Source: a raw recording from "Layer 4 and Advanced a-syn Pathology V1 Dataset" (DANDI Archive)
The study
Alpha-synuclein preformed fibrils, which seed Lewy-like aggregates, were injected into mouse primary visual cortex (V1). Neuronal calcium was then imaged in vivo, in layer 4 at 3-6 months after injection and, in other mice, at an advanced stage of pathology.

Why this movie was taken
It is one of many visual-stimulation and spontaneous runs collected to follow V1 activity; it was not chosen for what it shows. Live Scnn1a-Cre:GCaMP8s mouse, 4 months after injection; the file does not say whether it received fibrils or was a control. The run is labelled DG, read as drifting gratings; stimulus times are not stored. Two-photon imaging of GCaMP8s, targeted mainly to layer 4 excitatory neurons: it brightens when they fire and does not label aggregates. Left: fluorescence, fixed contrast. Right: same field, dF/F above each pixel's 30th percentile in this clip, black 0% to white +79%; fine speckle is noise, embossed edges are tissue motion. 150 frames, 0.4 s apart, 0-59.6 s, each averaging 4 raw frames (10 Hz), so fast events are blurred. The clip is 600 of 1500 raw frames, rigidly aligned (shifts up to 4 px) and smoothed; bleaching uncorrected. Scale not recorded; orientation may be rotated or mirrored.

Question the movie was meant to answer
Which cells, if any, change in fluorescence during the run, when, and do they change together or separately?

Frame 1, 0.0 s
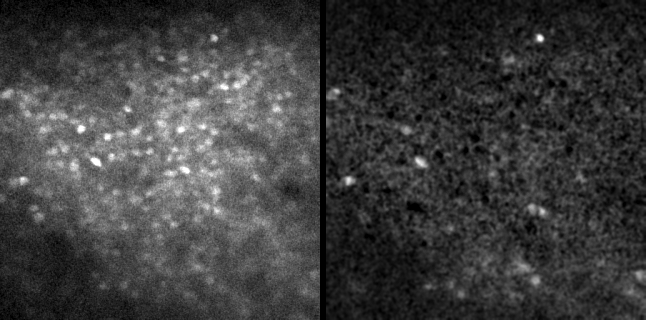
Layer 4 excitatory neurons are V1's main cortical entry point for visual input: they receive thalamic axons, excite one another and pass the signal up to layer 2/3. When one spikes, calcium enters through voltage-gated channels and GCaMP8s brightens within tens to hundreds of milliseconds, then dims as calcium is cleared. In healthy V1, a drifting grating drives mainly the cells tuned to its orientation and direction, so responses should be selective. The study asks whether seeded alpha-synuclein aggregation alters this activity, but this animal's treatment is unknown and aggregates are invisible here.

At the start the population is sparsely active. Of the scores of labelled somata packed across the middle of the field, only about ten stand clearly above their own baseline, including one isolated cell near an edge of the labelled band, an elongated soma and two touching neighbours. Several equally bright somata barely register in dF/F, so their brightness probably reflects high indicator expression or steady resting calcium rather than current firing. A hazier patch beyond the dense band could be active neuropil or out-of-focus cells. Because the active cells are scattered, they may share a drive or be firing independently; one frame cannot separate these, nor tell whether a grating is on.

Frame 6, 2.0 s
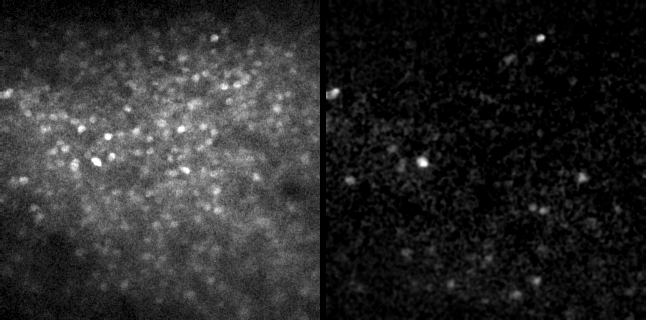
Shared and cell-specific signals separate over these two seconds. The diffuse signal between somata holds until about 1.2 s, then falls over most of the field by 2.0 s, and the hazy patch beyond the dense band fades with it, leaving a few discrete somata. This is probably pooled calcium in axons and dendrites subsiding as a shared drive ends: the somata keep their contrast against their surroundings, which argues against a focus shift, and the fall is too abrupt for bleaching.

Individual neurons do not simply follow that decline. The touching pair is strongest near 0.4-0.8 s, then weakens together, consistent with common input or with light spilling between neighbours. Another soma near them brightens by 0.4 s and stays up through 2.0 s, suggesting repeated spiking. The isolated edge cell also remains active. The elongated soma is bright again at 2.0 s, but its dip near 1.2 s coincides with tissue motion, so renewed firing is uncertain. Without stimulus times, none of this can be assigned to a grating.

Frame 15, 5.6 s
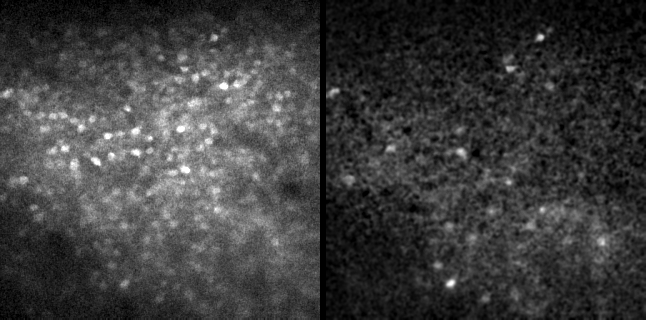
The network passes through a quiet phase and then becomes active again with a partly different set of neurons. The diffuse signal reaches its low around 2.8-3.6 s, begins to recover by 4.0 s, and at 5.6 s is raised over much of the field, most clearly in a hazy patch beyond the dense band. This reversal rules out bleaching and probably reflects pooled neuropil calcium following shared input or arousal. The tissue moves slightly at 5.6 s, but the somata stand out as clearly as before, so a focus shift is an unlikely cause.

Individual cells keep their own timing. The elongated soma fades over more than two seconds, leaving only a small residual by 4.8 s; that is slower than indicator clearance alone, so its firing probably tapered. The isolated edge cell stays elevated throughout. Of two adjacent somata, one fades by 4.0 s while the other persists, so they are not simply sharing light. A soma beyond the band climbs from 4.4 s as others decline, and another within the band becomes bright at 5.6 s. A handover between tuned groups is possible, but cannot be tied to a grating.

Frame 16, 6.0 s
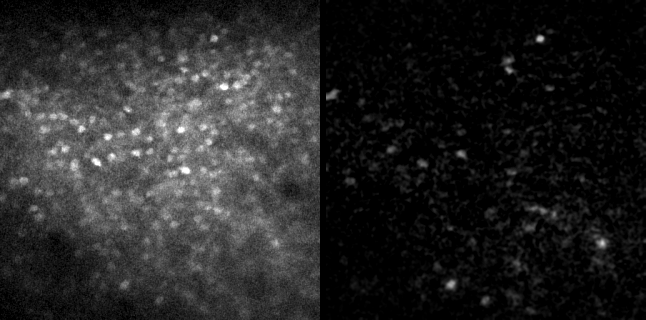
The diffuse signal between somata drops by about 14% across nearly the whole field within 0.4 s, while several neurons stay well above baseline. This fits pooled calcium in axons and dendrites falling as a shared drive ends: in V1, GCaMP8s fluorescence halves about 0.14 s after a visual stimulus stops (PMC10060165), so 0.4 s is long enough. The tissue shifts slightly between these frames, but the somata keep their contrast as the haze goes, so neither a focus change nor a drop in illumination explains it well. The hazy patch beyond the dense band keeps a little more signal than its surroundings, suggesting that local activity there outlasts the rest.

The isolated edge cell and two somata beyond the band remain bright, so their calcium signals are not just part of the field-wide change. The soma that had brightened within the band at 5.6 s is weaker but still elevated, consistent with calcium clearing after a short burst. The elongated soma reappears faintly, and one small soma gives way to a streak; with the tissue moving, neither is secure evidence of firing.

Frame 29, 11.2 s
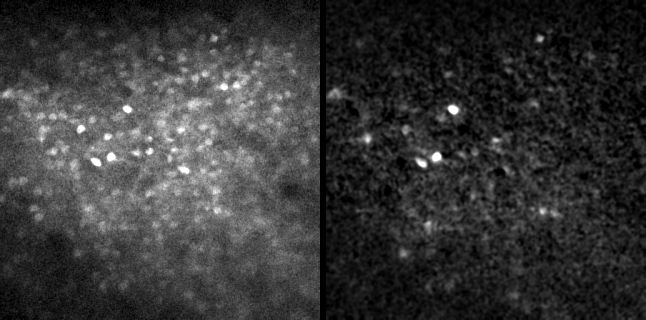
Two separate layer 4 neurons switch on together at 8.0 s and stay bright through 11.2 s. Both go from near baseline to the top of the display within 0.4 s, in the same step as a field-wide rise of about 12% in the diffuse signal, so a shared input, perhaps a grating onset, probably recruited the two cells and the surrounding neuropil at once. They remain bright at 9.6 s, when the diffuse signal is low again, so a focus change cannot explain them. In V1, GCaMP8s fluorescence halves in about 0.14 s after a stimulus ends (PMC10060165), so a plateau this long points to repeated firing, although the clipped display hides its shape. Cells between them stay quiet, suggesting selective input, perhaps matched tuning.

The elongated soma, beside one of these two, brightens modestly at 6.4-7.2 s, is low at 8.8 s when its neighbour is at its brightest, then rises by 10.4 s and further by 11.2 s. It therefore has its own later activation rather than borrowed light. Another soma toward one end of the band climbs with it and is strong by 11.2 s. The two somata beyond the band fade by 8.8 s, while the isolated edge cell remains active.

The diffuse signal subsides between 8.4 and 9.6 s and returns by 10.8-11.2 s while the somata keep their contrast, so shared neuropil drive or arousal explains it better than a focus change.

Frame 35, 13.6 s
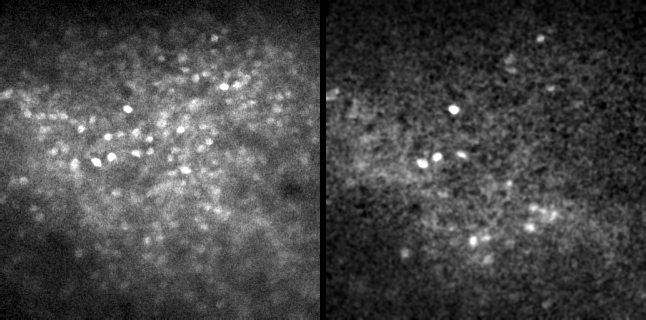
A new group of layer 4 neurons comes on abruptly at 13.6 s, after about two seconds in which activity was thinning out. The elongated soma fades in steps from 12.0 to 13.2 s, as expected when firing slows and calcium is cleared, then returns to full brightness within 0.4 s, probably a fresh burst. A soma on the other side of its bright neighbour, weaker at 13.2 s, brightens with it, and so do several somata beyond the dense band. Near-simultaneous onset in separate places suggests shared input, perhaps a grating onset or arousal. Meanwhile the band soma that had joined by 11.2 s weakens after 12.4 s.

The diffuse signal rises too, to its highest so far, mainly around one end of the band and beyond it, and little elsewhere. That patchiness favours local neuropil activity. The tissue moves around 13.2 s, but by 13.6 s the somata are sharper, so a tilt in focus is an unlikely cause.

The two long-active neurons hold their plateaus to 13.6 s. Both sit at the top of the display, so neither a gradual weakening nor a joining of the new rise could be seen in them.

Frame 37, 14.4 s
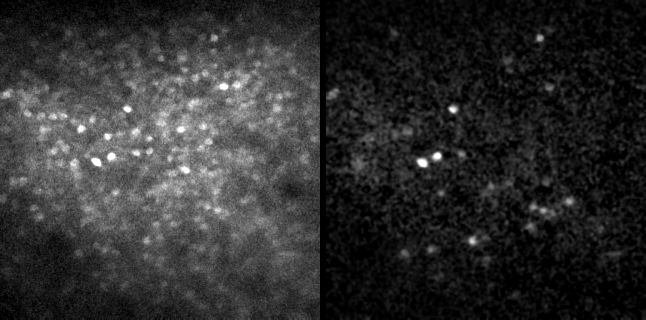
The group that came on at 13.6 s does not stay together: its members fade at different rates, as expected if a brief shared input ended while some cells kept firing. The elongated soma stays at full brightness through 14.4 s, but the soma on the far side of its neighbour is down to about 60% of its peak by 14.0 s and sinks further. That is within the speed of GCaMP8s clearance, whose half-decay in V1 is about 0.14 s (PMC10060165), and the other somata stay sharp, so its firing probably stopped soon after the joint onset. The cluster beyond the dense band dims more gradually, consistent with tapering firing. A nearby soma peaks around 14.0 s, then weakens, while another beside it and one at the cluster's edge emerge at 14.0 s and persist, so recruitment was staggered.

The elongated cell's neighbour stays at the top of the display, while the other long-active cell begins to dim by 14.4 s, so even these two, which started together, need not end together. The diffuse signal falls in two steps, lingering at one end of the band, probably as local neuropil activity subsides.

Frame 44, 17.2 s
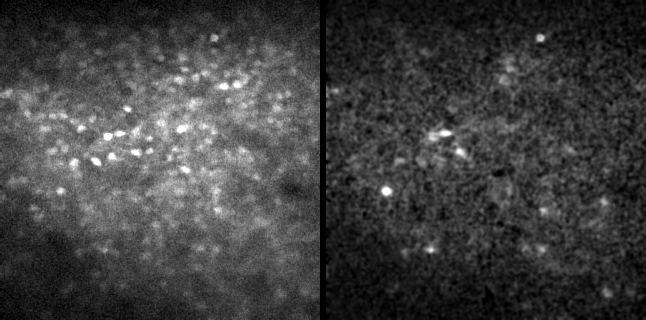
Two sets of layer 4 neurons exchange activity, with the old set fading before the new one starts. The elongated soma, its neighbour and the other long-active cell decline together from 14.4 s and are faint by 16.0 s. They keep fading while the diffuse signal first drops and then recovers, so refocusing alone is unlikely. The decline of more than a second is slower than GCaMP8s clearance after a sudden stop, so firing probably tapered as a shared input weakened.

A soma beside the dense band, faint at 16.4 s, becomes intensely bright by 16.8 s and stays so, which indicates a strong burst. At 17.2 s a close pair within the band brightens, along with the soma on the far side of the elongated cell's neighbour, its second response after 13.6 s. Tissue motion could distort the pair. These onsets are spread over about a second, but they follow a rise of about 20% in the diffuse signal between 15.6 and 16.4 s, so one shared input reaching cells with different thresholds or latencies is as likely as separate triggers. The isolated edge cell remains active throughout, apparently independently.

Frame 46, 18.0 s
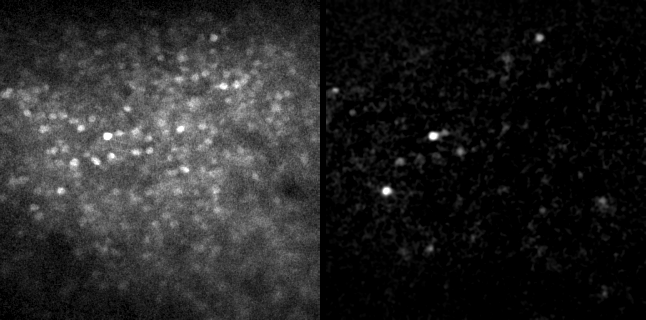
The close pair proves to be two neurons with different timing. The member that was weaker at 17.2 s reaches full dF/F brightness by 17.6 s and holds it at 18.0 s, while its partner fades to a faint trace. The first cell brightens against a field-wide dimming, so neither refocusing nor shared light explains its rise, and it is probably firing a burst. Its partner's decline fits calcium clearance after a brief response. The two started close together at 17.2 s, but peaked and ended apart.

The soma beside the dense band stays intensely bright, so its firing probably continues. The soma on the far side of the elongated cell's neighbour weakens, and most somata beyond the band fade too. The diffuse signal falls in two steps almost everywhere while the somata lose little contrast, so it is probably subsiding neuropil drive. The isolated edge cell remains active, so a few neurons outlast the shared decline.

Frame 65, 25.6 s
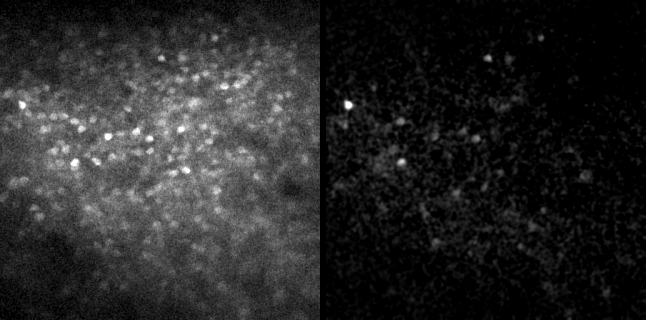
The layer 4 population passes through a lull and then recruits a different set of neurons. The bright member of the close pair and the soma beside the dense band fade from 18.0 s and are faint by 21.6 s. They stay weaker at 20.4 s although the diffuse signal rises, so refocusing alone cannot explain it. A decline over several seconds is slower than GCaMP8s clearance, so firing probably tapered off.

New activity comes in steps. A soma near the fading one brightens at 20.0 s, then weakens. At 22.4 s three well-separated cells start together as the diffuse signal rises: a band soma that turns bright at once and persists, one at the band's end and one at the margin. The band's end cell is weak at first and jumps to full brightness at 23.6 s, then holds, probably through sustained firing; the marginal cell stays more modest. Another band soma peaks at 23.6-24.0 s and fades over about 1.5 s, as after a brief burst.

The isolated edge cell, active since the start, has been sinking slowly all along without clear transients and is now well below half its initial rise, so its firing, or the calcium it left behind, is subsiding over tens of seconds. The joint step at 22.4 s suggests a shared input, with later joiners following other drives.

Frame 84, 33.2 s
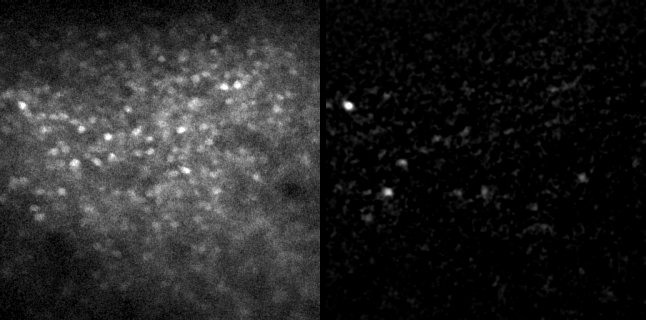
Layer 4 activity narrows to a few neurons holding long responses while others join briefly. The soma at the band's end slackens around 26.8 s, is intense again by 27.6-28.0 s and stays so through 33.2 s. It is just as bright when the diffuse signal is low at 29.6 and 33.2 s, so it is probably firing repeatedly; other somata keep their contrast at 26.8 s, so the dip is more likely a lull in its firing than a focus shift.

The soma beside the dense band that fired from 16.8 s and went quiet by 23 s is recruited again: at baseline at 28.4 s, it is strongly active by 29.2 s. It sags by 31.6 s, recovers at 32.4 s and weakens again, suggesting at least two bouts of firing. Two somata within the band brighten modestly at 29.6 s too but fade by 30.8 s, so any shared input held them only briefly. The soma across the field that was active near 0.4-2 s also returns, strong from 27.6 s, brightest at 29.2 s and weak by 33.2 s, on its own schedule. The bright band soma of 25.6 s fades, then partly recovers from about 31.2 s.

The diffuse rises peaking at 28.8 and 32.0 s reverse within about a second and leave the somata as sharp as before, so they are probably bouts of neuropil activity despite slight tissue motion.

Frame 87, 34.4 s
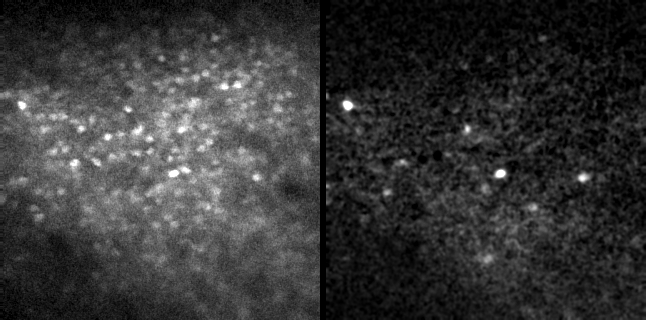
Several layer 4 neurons are recruited together against a few already active cells. A soma at the lower margin of the dense band, undetectable in dF/F at 33.6 s, is bright by 34.0 s and brighter still at 34.4 s, consistent with a burst of spikes. The bright soma touching it barely changes, so the response is probably not shared light. The recurrently active soma across the field strengthens at 34.0 s too, another within the band emerges then and grows, and one beyond it appears by 34.4 s. This clustering favours shared input, perhaps a grating or arousal.

The diffuse signal also rises at 34.0 s, when round, soma-sized gaps appear within it and a previously bright soma nearly vanishes from the fluorescence, so the tissue is displaced in that frame. By 34.4 s most somata have regained their contrast, while the diffuse signal is higher still and the new cells are brighter. The displacement therefore does not account for either, and both probably reflect real activity; the haze is then strongest beyond the band.

The soma at the band's end stays intense throughout, while the reactivated soma beside the band stays weak, so both retain their own timing.

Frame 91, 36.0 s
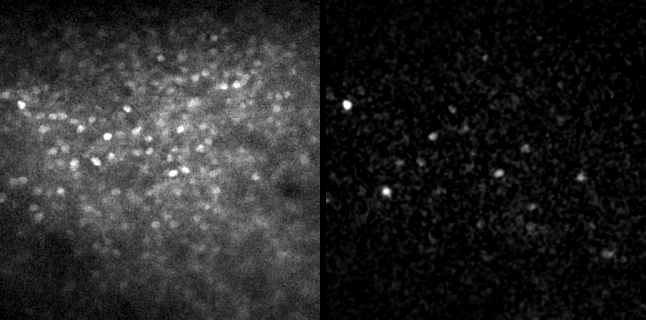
The layer 4 population hands over part of its activity: the group recruited at 34.0-34.4 s subsides while other neurons come on. The soma at the lower margin of the dense band dims by 36.0 s, probably as firing tapers, and the within-band soma that had joined it is nearly gone. The cell beyond the band is lost by 35.2 s.

The soma beside the band reverses its fade, strengthening by 34.8 s and turning bright at 35.2 s, probably with a new burst. Another band soma emerges at 35.2 s, and a few more appear at 35.6 s. Several remain visible at 36.0 s, when the diffuse signal collapses within 0.4 s, so they are not just part of the haze.

That collapse leaves soma contrast almost unchanged, so it probably reflects neuropil calcium falling as a shared drive ends. The tissue was slightly displaced at 35.2 s, when some soma-sized gaps showed, so the weakest newcomers near those gaps remain less certain. The band's end cell stays intense, probably still spiking.

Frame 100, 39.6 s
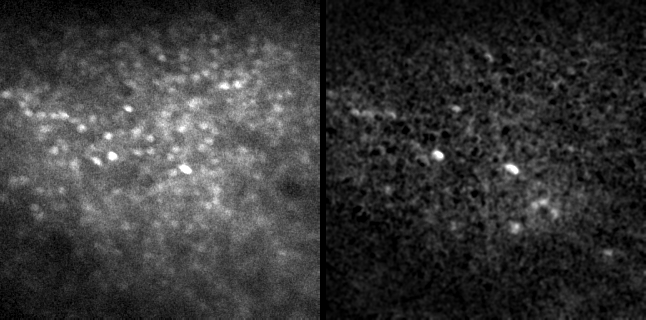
The layer 4 population goes through a short lull, then two band neurons fire strongly together. The soma at the band's end, active since about 23 s, fades from 36.8 s and is near baseline by 39.6 s. Its decline spans more than a second, so firing probably tapered. The soma beside the band dims too, along with an adjacent cell that emerges at 36.4 s and peaks at 36.8 s, probably after a brief burst. By 37.6 s little else is active.

By 39.2 s two well-separated somata are intense, having risen together at about 38.8 s, and they stay so at 39.6 s. One is the elongated cell's neighbour, which held a plateau from 8 to 14 s; its companion then, the other long-active cell, now rises only weakly. The other is the bright partner of the lower-margin cell that responded at 34 s; that cell now stays quiet, so even touching neurons follow different drives. Their joint onset suggests shared input, perhaps matched tuning, though chance remains possible. It precedes the large diffuse rise at 39.6 s, so that rise did not create it.

That rise carries soma-sized gaps and a slight loss of soma contrast, so the tissue moved. A stronger loss at 37.6 s came with a dim field, however, so motion alone does not raise the haze and neuropil activity probably contributes. Beyond the band, a soma visible from 38.4 s is joined by others, so local recruitment there is plausible.

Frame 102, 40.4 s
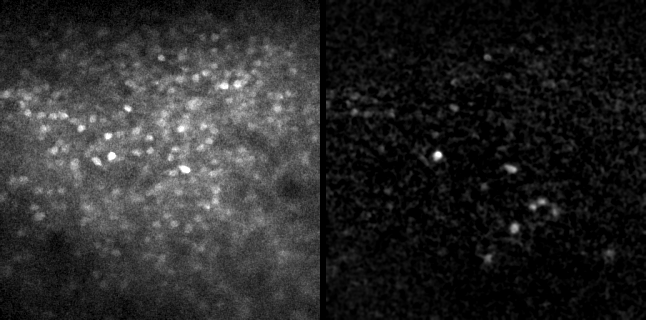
The two band neurons that came on together now separate. One stays intense through 40.4 s, so it is probably still spiking. The other, nearer the group beyond the band, dims in two steps while remaining above baseline, consistent with firing slowing and calcium being cleared. Their shared onset therefore did not produce responses of equal duration.

The diffuse signal falls across nearly the whole field over the same 0.8 s. The soma-sized gaps are largely gone by 40.0 s, when the haze is still raised, so the tissue settles before most of the haze clears; the rest of the fall probably reflects neuropil quietening. Beyond the band, the group survives that fall: what was hazy at 39.6 s resolves by 40.0 s into three small sources in an arc with a fourth nearby, and all persist at 40.4 s. This strengthens the case for local recruitment of neighbouring neurons, perhaps by shared input. A further cell, barely detectable at 40.0 s, emerges at 40.4 s against the dimming, so it may be joining late.

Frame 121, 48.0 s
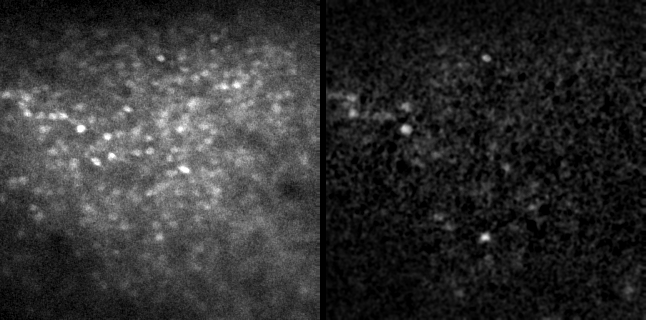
The layer 4 population hands activity from one long-responding neuron to a new set. The bright band soma active since about 39 s stays intense to 42.8 s, even with the diffuse signal at its lowest, then dims at 44.0 s, is faint by 45.6 s and stays low afterwards. That gradual end suggests firing tapered. Its earlier partner, weak at 41.6 s, recovers by 42.8-43.2 s, perhaps through renewed spiking. The group beyond the band largely subsides by 42.8 s.

A different soma beyond the band emerges at 43.6-44.0 s, is bright against the dark field at 45.6 s and stays active through 48.0 s, probably through repeated firing. In the row at one end of the band, one soma brightens at 43.2-43.6 s and an outer one peaks around 45.6 s. At 46.4 s an inner soma and its weaker neighbour start together with a marginal cell as the diffuse signal rises, suggesting shared input. The order along the row does not suggest a spreading wave; successive drives to different cells fit better.

The somata soften only slightly in the diffuse rise to 48.0 s, as in frames without such a rise, so pooled neuropil calcium is the likelier source.

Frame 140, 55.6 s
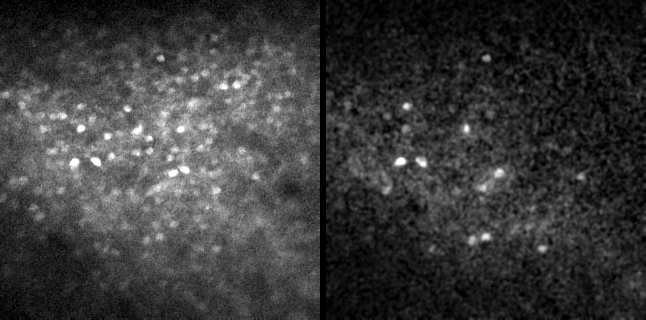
Layer 4 activity narrows to a few neurons, then a new group fires strongly by 55.6 s. One band soma leads, the same cell that was bright at 22.4-25.6 s: it is intense at 54.4 s, while the diffuse signal is fairly low, and stays so at 55.6 s, probably through repeated spiking. The elongated soma beside it, a trace at 54.4 s, strengthens from 54.8 s, a separate band soma joins by 55.2 s and the lower-margin cell at 55.6 s. Those last two were also recruited together at 34 s, and the soma across the field that joined them then is weakly active again. Clustered but staggered onsets, with a partly repeated membership, suggest shared input to cells with different thresholds or tuning.

In the row, the inner soma fades unevenly to a weak signal while its previously weaker neighbour turns bright, so the two exchange prominence rather than share a drive. The soma beyond the band active since 44 s persists, even at the diffuse lows, though weakly around 54 s; another near it peaks around 52.8-53.2 s, then weakens. Two cells bright at 52.0 s quickly dim, perhaps after brief bursts.

The diffuse rise from 54.0 to 55.6 s is patchy and the somata stay sharp, so neuropil activity explains it better than refocusing.

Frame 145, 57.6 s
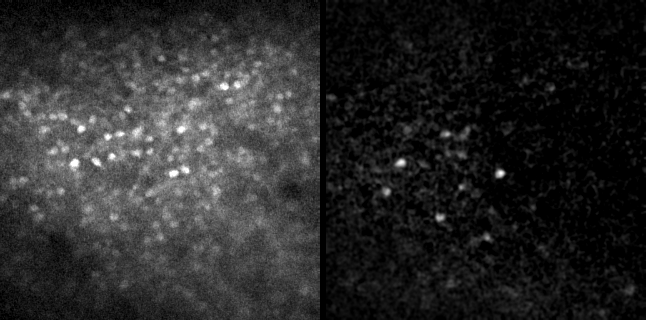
The group that came on by 55.6 s breaks up, leaving two layer 4 neurons with sustained responses and a smaller set of newcomers. The leading band soma stays bright to 57.6 s apart from a motion-distorted moment at 56.4 s. The lower-margin cell strengthens at 56.0 s and also holds. Both outlast the deep diffuse fall at 57.2-57.6 s, so they are probably still spiking. The elongated soma beside the leader weakens by 56.8 s and the separate band soma fades too, as expected after brief bursts, though motion obscures their exact offsets. The soma beyond the band active since 44 s finally fades.

Meanwhile, a soma below the band emerges at 56.4 s, is clear by 56.8 s and remains active in the darkening field; the soma beside the band that fired at 16.8, 29.2 and 35.2 s, weakly up since about 55 s, is also clear. Two more, between the row and the margin, last only from 56.0 to 56.8 s, so motion makes them insecure. At 57.6 s the brief partner of the close pair at 17.2 s brightens modestly.

The diffuse signal is already near its peak at 56.0 s with the somata sharp; the soma-sized gaps come only at 56.4-56.8 s, so the motion accompanies the haze but does not create it. The later fall probably reflects neuropil quietening.

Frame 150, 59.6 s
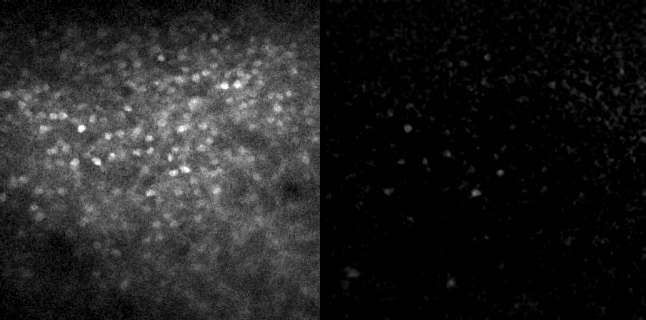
The layer 4 population winds down as the clip ends, with one late neuron firing against the decline. The leading band soma weakens from 58.0 s and is nearly at baseline by 59.6 s. The lower-margin cell holds longer, then dims, and the soma below the band fades too. Their gradual, unequal declines suggest that firing tapered separately as calcium was cleared.

A soma near the lower-margin cell, barely visible at 58.0 s, is intense by 58.4 s, stays strong at 58.8 s and then fades, consistent with a brief burst; it is one of the two cells that flashed at 52.0 s. The tissue is displaced at 58.0 s and the somata are crisper at 58.4 s, so refocusing may have helped reveal it, but its later dimming in still-sharp tissue favours real activity. The faint band soma of 57.6 s persists weakly, as do one soma and a hazy patch beyond the band, whose firing is less certain.

Over the clip, cells differ in how long they fire, but their onsets are not independent: they bunch together more than chance predicts, often as the diffuse signal rises. Shared inputs therefore probably start many responses. Without stimulus times or treatment, neither grating tuning nor a pathology effect can be inferred.

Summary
Layer 4 excitatory neurons receive thalamic input, excite one another and drive layer 2/3. GCaMP8s reports their spiking through calcium entry. Here scores of labelled somata were visible, but typically fewer than ten, and at most about seventeen, were clearly active at any moment.

An isolated edge cell was brightest at the start and sank slowly, reaching baseline by about 38 s. Two separated neurons came on together at 8.0 s and held to about 14 s. A scattered group joined at 13.6 s, then broke up, and other cells took over at 16.4-18 s. Three cells started at 22.4 s; one, at the band's end, was intense from 23.6 s and, apart from a dip near 26.8 s, stayed so until it faded after 36.8 s. Further groups started near 34, 38.8, 46.4 and 54.4-55.6 s. Activity wound down by 59.6 s.

Many declines took over a second, suggesting tapering firing. The diffuse signal rose and fell repeatedly, probably as neuropil activity.

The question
Individual cells clearly change, both separately and together. They are separable: at 9.6 s two neurons are bright while the diffuse signal is low; at 18.0 s one of a close pair brightens as the other fades; by 39.2 s one of two touching cells is intense while the other stays quiet. But onsets cluster more than expected if each cell's timing were shifted at random (p < 0.001), notably at 8.0, 13.6, 16.4-17.2, 22.4, 34.0, 46.4 and 54.4-55.6 s, and tend to coincide with diffuse rises. Members then fade at different rates.

The field-wide changes are mostly real fluorescence changes rather than focus shifts: contrast of 201 stable somata did not depend on the diffuse signal. Brief displacements occur, as at 34.0, 37.6, 56.4 and 58.0 s, but with both bright and dim haze. In layer 2/3 of V1, neuropil responds reliably to moving gratings and is coherent over at least 200 µm (PMC5519560). Stimulus times and treatment are missing, so neither grating tuning nor a pathology effect can be judged.

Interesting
The diffuse rises recur about every 3.8 s, and another mouse's grating run shows a similar 4.0 s rhythm. This may be the stimulus cycle, but two other grating runs show it weakly and one spontaneous run has some power there too, so I am unsure. The stimulus log would settle it.

Neurons are reused. The soma beside the elongated cell fires at 8-15 and 39-45 s; the soma beside the band at 16.8, 29.2 and 35.2 s; one band soma at 22.4 and 54.4 s. The lower-margin cell and a separate band soma start together at 34 and again at 55 s. I am confident of the positions but unsure whether this is an ensemble answering a repeated stimulus. Aligning cells to the log across the full run would test it.

Responses lasting seconds, over ten in the band's end cell, far outlast the indicator, whose half-decay after a grating in V1 is about 0.14 s (PMC10060165). Sustained drive is likely; hyperexcitability is possible but speculative. In fibril-seeded somatosensory cortex, activity and synchrony rise (PMC8643497). Full-rate traces in fibril and control mice, with electrophysiology, could test this.

